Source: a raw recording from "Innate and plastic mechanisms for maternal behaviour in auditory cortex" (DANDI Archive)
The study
Isolated mouse pups emit ultrasonic distress calls, and virgin females can learn to retrieve them while co-housed with a mother and litter. The authors imaged calcium in excitatory or inhibitory auditory cortex neurons of female mice during tones, pup calls and calls morphed in tempo, to ask how much call sensitivity is innate and how experience and oxytocin shape it.

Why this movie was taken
NV103 (C57BL/6) is a pup-naive virgin, never co-housed, imaged on three consecutive days as a control for hearing calls under the microscope; this is day 1. Morphed calls with changed inter-syllable intervals were played; the session label suggests prototype call 61f. Sound times are not stored. One grey panel shows in vivo two-photon imaging of a calcium indicator (type not recorded) in excitatory neurons; cells brighten as calcium rises with firing. The clip is 58.11 s (228 frames, about 0.26 s apart) from raw frames 1090-1323 of 1620. A 7-frame (1.8 s) running mean and spatial smoothing blur brief events; flickering grain is photon noise. Motion and bleaching are uncorrected; scale and depth are not given, and the picture may be rotated or mirrored.

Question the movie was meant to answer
Do excitatory neurons in this field change brightness while morphed pup calls are played to a pup-naive female, and if so, which and when?

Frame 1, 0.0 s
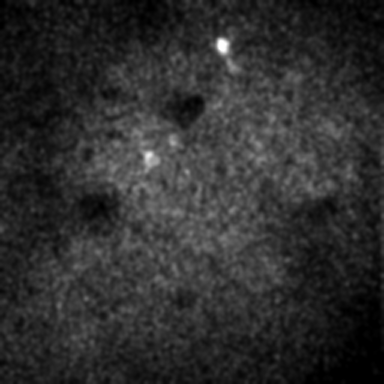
Excitatory neurons of the auditory cortex are being watched in a living, pup-naive virgin female through a calcium indicator. When such a neuron fires, calcium enters through voltage-gated channels, binds the indicator and raises its fluorescence, and pumps and buffers then clear the calcium over a second or so. In other work, auditory cortex excitatory cells respond sparsely to sound, held in check by local inhibition, and in naive females tuning to call tempo tends to be narrow and centred on the natural rhythm. The experiment asks which cells here respond when the inter-syllable interval is changed.

At this moment few cells stand out. Diffuse signal fills the tissue, probably from the neuropil, the mesh of indicator-filled dendrites and axons. The larger dark gaps are probably blood vessels or their shadows, and the small dark spots may be unlabelled or dim cell bodies. One compact, very bright body has a short process trailing from it, probably a soma with a dendrite. Beyond the largest gap lie a bright cell-like cluster and a fainter neighbour. One frame cannot separate recent firing from heavy indicator expression or a chronically calcium-loaded cell; only brightening and decay would show activity. Without sound times, no signal can yet be tied to a call.

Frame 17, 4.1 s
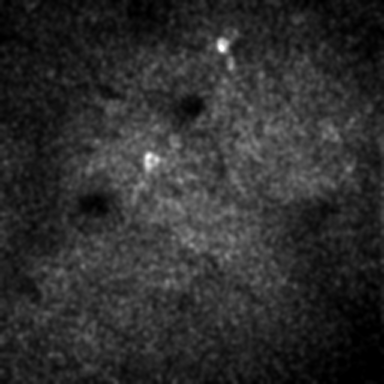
The brightest body loses calcium signal early in this interval, while the rest of the field barely changes. Its brightness above its surroundings falls by about half between 0 and 2.1 s, then recovers to about three quarters by 4.1 s. Clearance after firing that began before the clip would produce such a fall, and renewed firing the partial recovery. The small neighbour beside the largest gap also dims, from about 80 to 50 units above the neuropil. A slight focus change may add to this, because fine contrast across the field drops by about 7% near 3 s. That is small beside a halving, and the sideways drift is only a few percent of a soma's width.

The bright cluster beyond the gap gains about a third by 1.3 s and then holds, which could be weak activity or settling of the tissue. Its size and single outline make it probably one soma, roughly wedge-shaped. A darker centre seems to show by 4.1 s, but photon grain alone can draw or erase such detail, so whether the nucleus lacks indicator stays open. The vessel-like gap's changes of outline are no larger than that grain, so they are not evidence of a depth shift.

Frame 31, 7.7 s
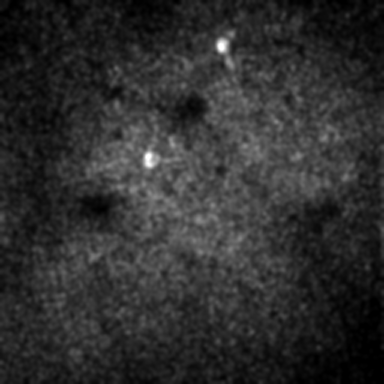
The excitatory neurons are quiet in this interval, with no rise and decay in any single cell. The brightest body holds a nearly steady level, about three quarters of its starting brightness, and the small neighbour stays dim apart from a slight rise near 6.8 s that is within photon noise. The wedge-shaped soma is about 10% brighter around 5 to 6 s than at 7.7 s, also too little to call a response.

The wedge-shaped soma seems to lose its dark centre and to gain a thin side process, but its outline varies no more than grain would make a still cell vary. The same is true of the vessel-like gap. These details therefore say nothing reliable about depth, the nucleus or a dendrite. The neuropil brightens slowly by roughly 1 to 2% up to 7.5 s. This could be a weak rise in the activity of many axons and dendrites, or slow sway of the tissue, which also drifts sideways by a few percent of a soma's width. No population response to a call is evident.

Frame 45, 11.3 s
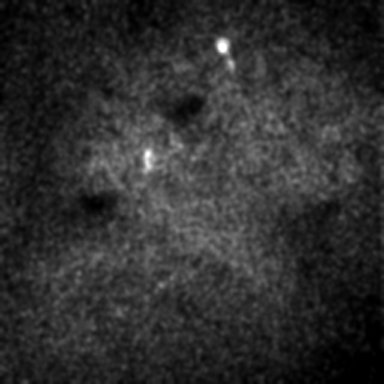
The brightest body and the small neighbour may share a weak calcium rise here, the first hint that two cells change together. The brightest body gains about a quarter between 7.7 and 9.2 s and falls back by 10.5 s, then starts to climb again. The neighbour brightens by about half and fades over nearly the same seconds. Each change is only a little above photon noise, so the pairing is tentative. A shared input, such as a call or a change in arousal, could drive both; a small focus shift could also brighten two small structures at once.

The wedge-shaped soma keeps its level, which argues against a general loss or gain of focus. By 11.3 s it looks like an upright strip; this is one of the few moments when its outline departs slightly from what grain would give, so a small sway may contribute. The largest gap does not change shape beyond the grain, and the oblique streaks in the neuropil are faint enough to be grain too. The neuropil falls and rises by only about 1%, so any activity is confined to few cells.

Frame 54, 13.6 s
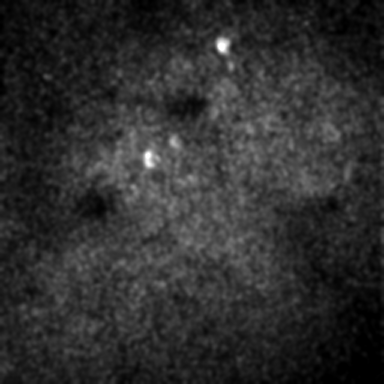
The small neighbour of the wedge-shaped soma gives the first clear candidate for a cell-specific calcium rise. Its signal above the neuropil grows about two and a half times between 11.0 and 12.7 s, then eases slightly by 13.6 s. The climb takes about as long as the movie's running mean, so the calcium may have jumped faster, as after a burst of spikes. The neuropil also brightens by about 2%, peaking at 12 s, and the brightest body gains about a tenth, so the cell may be joining a weak network event.

A focal shift explains this less well. The wedge-shaped soma and the vessel-like gap show no change beyond photon noise, although focus should alter them too. The C shape around a darker centre that the soma seems to take by 12.8 s, and the gap's apparent sideways extension, are within the variation that grain gives a still scene. Somata about 10 µm wide change rather little when the plane moves a few micrometres, but smaller structures change more (PMC7318612), so a small contribution cannot be excluded. Without sound times, the rise cannot be tied to a call.

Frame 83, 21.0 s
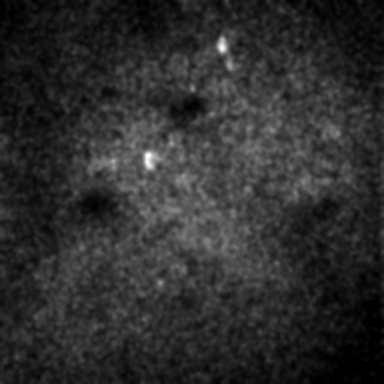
Two neurons stay active together for about five seconds and then lose their signal together. The small neighbour holds its raised level from 13.6 to about 18.4 s, while the brightest body climbs by a fifth to a peak near 17.6 s. A single burst would have decayed sooner, so repeated firing is the likelier source. Between 18.4 and 20.5 s the neighbour falls to about a quarter and the brightest body to about half, a pace that fits calcium clearance after firing stops.

A small spot in the neuropil beyond the largest gap brightens weakly from 17.3 to 19.5 s, just above noise, and fades with them. The neuropil itself rises by about 1.5% near 17 s and drops about 2% below its usual level by 19.5 s, so a shared network change is plausible. A depth shift remains possible for such small structures, but the wedge-shaped soma keeps its brightness throughout and the vessel-like gaps do not change beyond the grain. The soma's apparent ring and C are also within that grain, so they do not settle whether its nucleus is free of indicator. A call, a change of arousal or spontaneous firing could all have set the timing.

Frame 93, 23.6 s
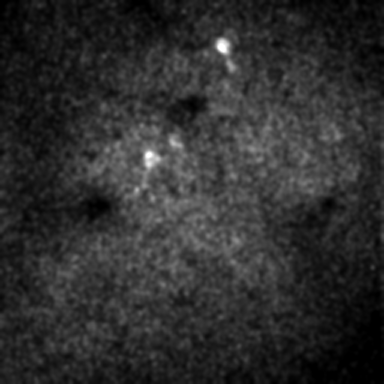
The same two neurons probably become active again together. The small neighbour climbs from its low at about 20.5 s to roughly five times that level by 23.3 s, and the brightest body regains about half as much again as its low. Both had fallen together just before, so they seem to share a drive, whether an input such as a call or the animal's arousal. The brightest body recovers more gradually, which fits separate cells with their own firing rather than one optical event.

The wedge-shaped soma stays at the same brightness, although a returning focal plane should affect it as well. Its change from a C to a wedge, and the sharpening of dark spots in the neuropil, do not exceed photon grain, so they do not support a depth change. A thin process seems to run from the soma's base by 23.6 s with bright points near it; it may be a real neurite, but the points are too faint to separate from noise. The neuropil rises by about 1% only. The neighbour's repeated rise and fall mark it as a dynamic cell, though not yet a sound-responsive one.

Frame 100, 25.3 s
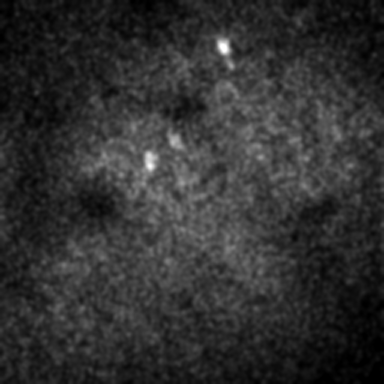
A brief change that calcium cannot explain now overlies the cells. From about 24 to 25 s the vessel-like gaps turn paler, and the unlabelled margins of the field begin to brighten with them. Tissue without indicator has no calcium signal to report, so stray light or a detector offset is the likely source. This, rather than a new depth alone, softens the gap edges. Fine contrast across the field also drops by about 7%, so a small movement probably occurs too.

Within this disturbance the small neighbour stays raised. It dips by about a quarter near 24.3 s and is back at its earlier level by 25.3 s, which fits continued firing, although its broader outline at the end differs slightly more than grain would allow and may be motion blur. The brightest body fades by about an eighth. The wedge-shaped soma drops a little and looks more upright, probably from the same movement. A faint ring between the brightest body and the largest gap by 25.1 s may be a dim soma with an indicator-poor nucleus, but its brightness does not rise above noise. No neuron gives a cleanly separable response in these seconds.

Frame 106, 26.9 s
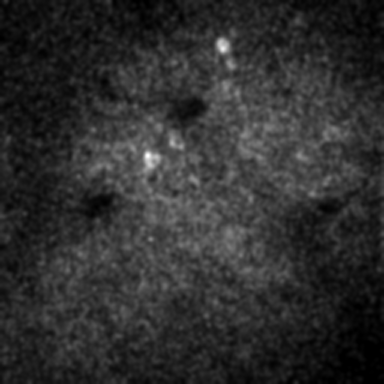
The small neighbour's calcium signal is high and then begins to fall, while the stray glow over the field passes. The glow peaks near 25.8 s in the unlabelled margins as well as in the tissue, and has mostly gone by 27 s. The vessel-like gaps therefore darken and regain crisp edges because the added light ends; this is not evidence that the focal plane returned to an earlier depth.

The neighbour holds its raised level until about 26.4 s and loses about a third by 26.9 s. Such a fall could be the start of calcium clearance. Because the neighbour is measured against its own surroundings, the even glow should not account for it. Its bent rim beside a dimmer centre may show cytoplasm around an indicator-poor nucleus, but the cell is too small and grainy here to be sure. The brightest body drifts down slightly, and the wedge-shaped soma stays a little dimmer than before, with no rise of its own.

The faint ring near the brightest body loses its outline, but its brightness never left the noise, so neither a transient nor a focus change needs to be invoked. After the glow is allowed for, the neuropil shows little change.

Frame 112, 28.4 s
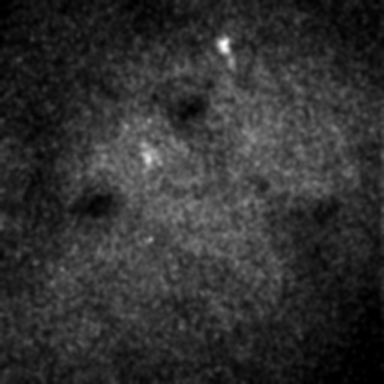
The brain moves at this point, and the cells' dimming is probably mostly that movement. The tissue slides sideways by about 5% of a soma's width, more than in the preceding seconds. The wedge-shaped soma loses about a third of its signal and its outline smears, a dim ring-shaped soma far across the neuropil fades by half, and fine contrast over the field falls by about 7%. Small bright points appear near the wedge-shaped soma that were not there before. Cells on both sides of the gap changing at once, with new detail appearing, is what a shifted optical section should give. A twitch or posture change could do this.

The small neighbour falls from a bent rim to a faint trace by 28.4 s. It had begun to dim before the movement, so calcium clearance may contribute, but the two cannot be separated here. The brightest body dims less.

The neuropil does the opposite and brightens by about 3%, beyond what the remaining stray light adds. Either many axons and dendrites become more active as the animal moves, or the plane enters brighter neuropil.

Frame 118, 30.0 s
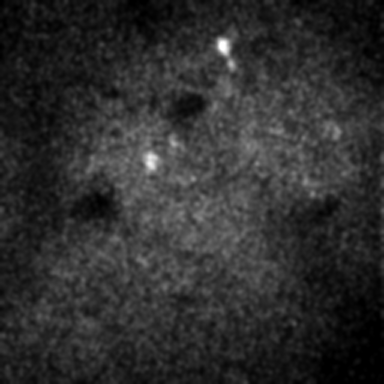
The tissue is settling back after its movement, and the cells return with it. The wedge-shaped soma regains its usual brightness by 30.0 s and gathers into a compact body, while the dim ring-shaped soma far across the neuropil reappears from 29.4 s. Fine contrast over the field recovers over the same second or so. Such a joint recovery is better explained by focus than by several neurons starting to fire. The sideways offset only partly reverses, so the section need not be exactly the earlier one.

The small neighbour also re-emerges beside the largest gap, roughly doubling between 28.4 and 30.0 s, and the brightest body brightens by nearly half from a low near 29.3 s. Both recoveries are probably partly optical; renewed firing may add to them, since the brightest body turns upward later than the wedge-shaped soma. The bead on its process may be a short segment of dendrite, and its brightness does not change beyond noise.

The neuropil falls back by about 3% towards its usual level, which closes the rise that accompanied the movement. No calcium response can be separated from the recovery here.

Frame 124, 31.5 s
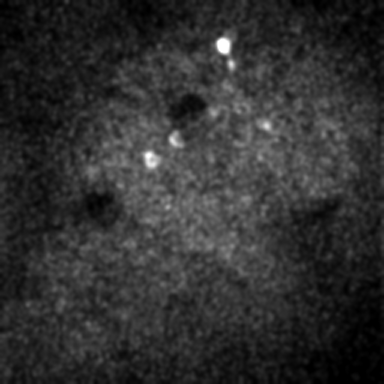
Several neurons now brighten together, a strong sign of shared calcium activity. A small spot in the neuropil beyond the largest gap rises from background within about 1.3 s, beginning near 30.2 s. The small neighbour nearly doubles over the same time, and the brightest body gains about a quarter. The neuropil rises by about 4%, while the unlabelled margins stay level, so this is not stray light. Many local axons and dendrites are therefore probably active with the cells, as a population response would look.

A focus change explains this less well. The tissue's sideways position holds fairly steady, the largest gap keeps its outline within the grain, and the dim ring-shaped soma far across the field fades instead of brightening. The wedge-shaped soma gains only slightly. Some refocusing after the recent movement may still add to the smallest structures.

The cause is unknown. A call is one candidate. Another is arousal: in mouse auditory cortex, brief whisking twitches with subtle body movement are represented in a subset of neurons, and sounds can trigger near-identical whisking (PMC13326863). Spontaneous activity is a third.

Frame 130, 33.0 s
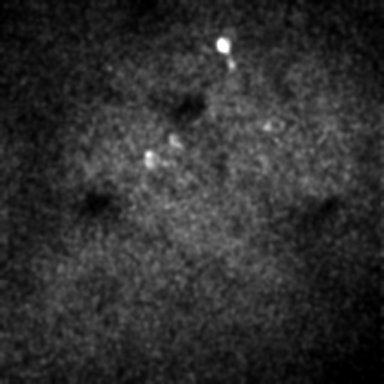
The shared calcium event reaches its peak near 32 s and then declines. The far-side spot, the small neighbour and the brightest body are all brightest between about 31.7 and 32.5 s. By 33.0 s the spot and the neighbour have each lost about a third and the brightest body about a tenth. The neuropil falls nearly back to its usual level. A decline over a second or so, in three separate cells and in the neuropil, is what calcium clearance after a common bout of firing should give.

The spot lies at the edge of a small, faint ring with a dark centre. The ring is probably a dim soma with an indicator-poor nucleus, and the spot either part of its cytoplasm or a neighbouring process lying against it.

The large vessel-like gap keeps its outline within the grain while this happens, so the decay meets the test set earlier fairly well. It is not a perfect test, because the tissue still sits slightly to one side after the movement. The wedge-shaped soma dims by about a fifth and the distant dim soma stays faint, which may be residual focus. Without sound times, the event cannot be assigned to a call.

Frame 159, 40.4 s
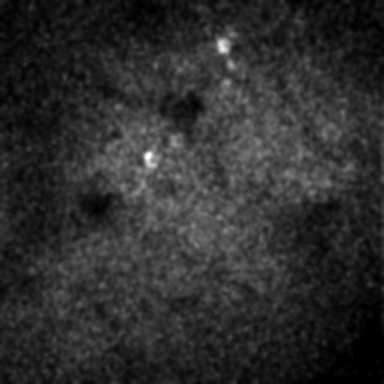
The far-side spot stays active for about seven seconds in all, with a second rise that other cells share. After its first decline it holds near two thirds of its peak until about 35.8 s, climbs again to over four fifths by about 37 s, and is back at background by 39 s. Two rises with a plateau between suggest repeated firing rather than one burst. The small neighbour drops to a low near 34.4 s, more than doubles by 38.0 s and falls again by 39 s. The brightest body dips at 34.3 s, peaks near 38 s and loses about a third by 40.4 s. The neuropil rises by about 2% near 37 s and drops by 39 s.

During the second rise nothing else in the field changes beyond photon noise: the gaps and the distant dim soma look as they usually do, and the sideways offset left by the movement has gone. Focus is therefore a weak explanation. The peaks are not simultaneous, which fits neurons sharing an input while firing on their own schedules. The wedge-shaped soma is slightly dim until about 37 s and shows no clear response; its apparent opening into a C is within the grain.

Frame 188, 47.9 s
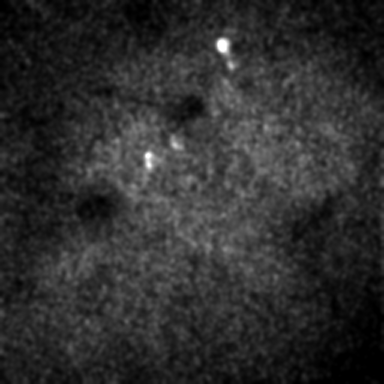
The brightest body and the small neighbour go through further rises, smaller than those near 32 s. The brightest body gains about a third from its low at 41.2 s to 43 s, dips near 44.3 s, then climbs by about two fifths to a peak near 47 s. The neighbour rises by nearly half to 42.8 s, eases by about a quarter at 44 to 45 s and recovers by 46.5 s. The two therefore move broadly together, as they have before, which points to shared drive rather than opposite behaviour. The far-side spot adds a weak rise near 47.3 s, and the neuropil gains about 1% at about the same time. Together these suggest a mild joint event, close to the limit of detection.

The soma far across the neuropil forms a ring that is clearest near 44 s, but its brightness stays within noise. It is better read as a dim, steadily labelled cell, probably with an indicator-poor nucleus, than as a cell that fired then. The wedge-shaped soma and the largest gap also change no more than grain would make them, so repeated depth changes are not needed to explain these seconds.

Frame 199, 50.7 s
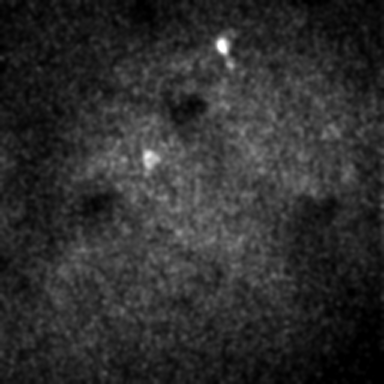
The small neighbour falls silent on its own here. Its signal drops to less than a third between 47.9 and about 49.7 s, until it merges with the neuropil, a pace that fits calcium clearance once firing stops. The brightest body stays near its high level, losing only a tenth or so, so the two cells separate after several seconds of moving together. That separation argues against a single optical event controlling both, although a tiny structure could still leave focus by itself. The far-side spot also returns to background, and the neuropil slips by about 1.5%, so local activity in general is probably lower.

The wedge-shaped soma keeps its brightness. It looks broader and blunter by 50.7 s, and the largest gap more lobed, but neither change exceeds what photon grain would give a still scene. A faint small ring far across the neuropil from 49.7 s is probably the same dim soma seen there before, again without a brightness change of its own. No neuron shows a calcium rise in this interval; the clear change is one cell's decline.

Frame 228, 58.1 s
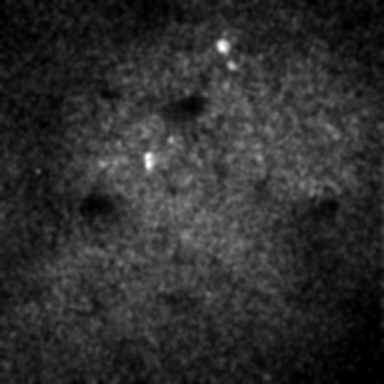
The clip ends with modest activity in the same few neurons. The brightest body loses about a quarter between 51 and 52.6 s, regains it by 56 s and fades again by the end. The small neighbour climbs from near background to about its usual middle level by 54 s and then wavers. The far-side spot stays silent. The wedge-shaped soma keeps a steady signal, its notch and two-lobed look lying within photon noise. The neuropil rises by about 1% near 54.8 s, which is close to its ordinary variation, and no stray light or large movement intrudes.

Over the whole clip, three small sites change far more than noise: the neighbour, the far-side spot and the brightest body. Their clearest joint rise, near 32 s, comes with a 4% rise in the neuropil, and another follows at 36 to 38 s. The vessel-like gaps keep their shape apart from grain, and definite tissue movement is confined mainly to about 27 to 30 s. Most of the changes are therefore probably calcium. Whether the calls cause them is unknown; motion-corrected traces aligned to sound times would be needed, and sparse or weak responses may still be hidden.

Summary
Auditory cortex excitatory neurons report firing here through an indicator that brightens as calcium enters, then dims as it is cleared. Over 58 s, most of this pup-naive female's field stays a diffuse glow, probably neuropil, with several dim ring-shaped somata around dark gaps that are probably vessels. Three small sites change far beyond photon noise. The small neighbour varies about sixfold above its surroundings: low near 20.5, 28.5, 34.5 and 50 s, high near 13 to 18, 23 to 26, 32, 38 and 43 to 47 s. The brightest body varies about twofold, often with the neighbour (correlation about 0.5). The far-side spot rises from 30.2 s, peaks near 32 and 37 s and is gone by 39 s. The bright wedge-shaped soma stays mostly steady.

All three sites peak near 32 s while the neuropil rises by about 4%, and again at 36 to 38 s with a smaller neuropil rise. Vessel-like gaps do not change outline beyond grain. A real movement at about 27 to 30 s dims and smears several cells, and a stray glow covers the field at about 24.5 to 27 s.

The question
Yes in part: excitatory cells in this field do change brightness while calls are played, and calcium is the best explanation for the neighbour, the far-side spot and the brightest body. The clearest events are the neighbour's rise at 11 to 13 s, the fall of the neighbour and the brightest body at 18.4 to 20.5 s, and the joint rises near 32 and at 36 to 38 s. During the last, the rest of the anatomy is stable within noise. Small focus changes may still add to such small structures, especially just after the movement. Whether calls drive the changes cannot be told, because sound times are missing. Arousal or movement is a real alternative: brief twitches are represented in a subset of mouse auditory cortex neurons, and sounds can trigger them too (PMC13326863). Weak or brief responses could be hidden by averaging.

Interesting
1. The brightest body shows no dark centre even when dim enough not to saturate the display. Nucleus-filled GCaMP neurons tend to respond less (PMC9699699), yet this one rises and falls repeatedly, so it is probably not simply calcium-overloaded. It also varies together with the neighbour in two other day-1 recordings of what looks like the same field (correlations about 0.7), one with tones, so they may share input or a common focus artefact. A calcium-independent fill would separate these.

2. The far-side spot lies on the rim of a dim ring-shaped soma and stays raised for several seconds. It may be part of that cell firing repeatedly or a process beside it. The same place brightens in the tone recording too. A depth stack would show which.

3. The wedge-shaped soma, steady here, brightens two- to threefold in separate, seconds-long events in the tone recording. It can therefore report activity, and may be driven by tones or by state rather than by these calls. Sound times and repeated trials for both stimuli would tell.

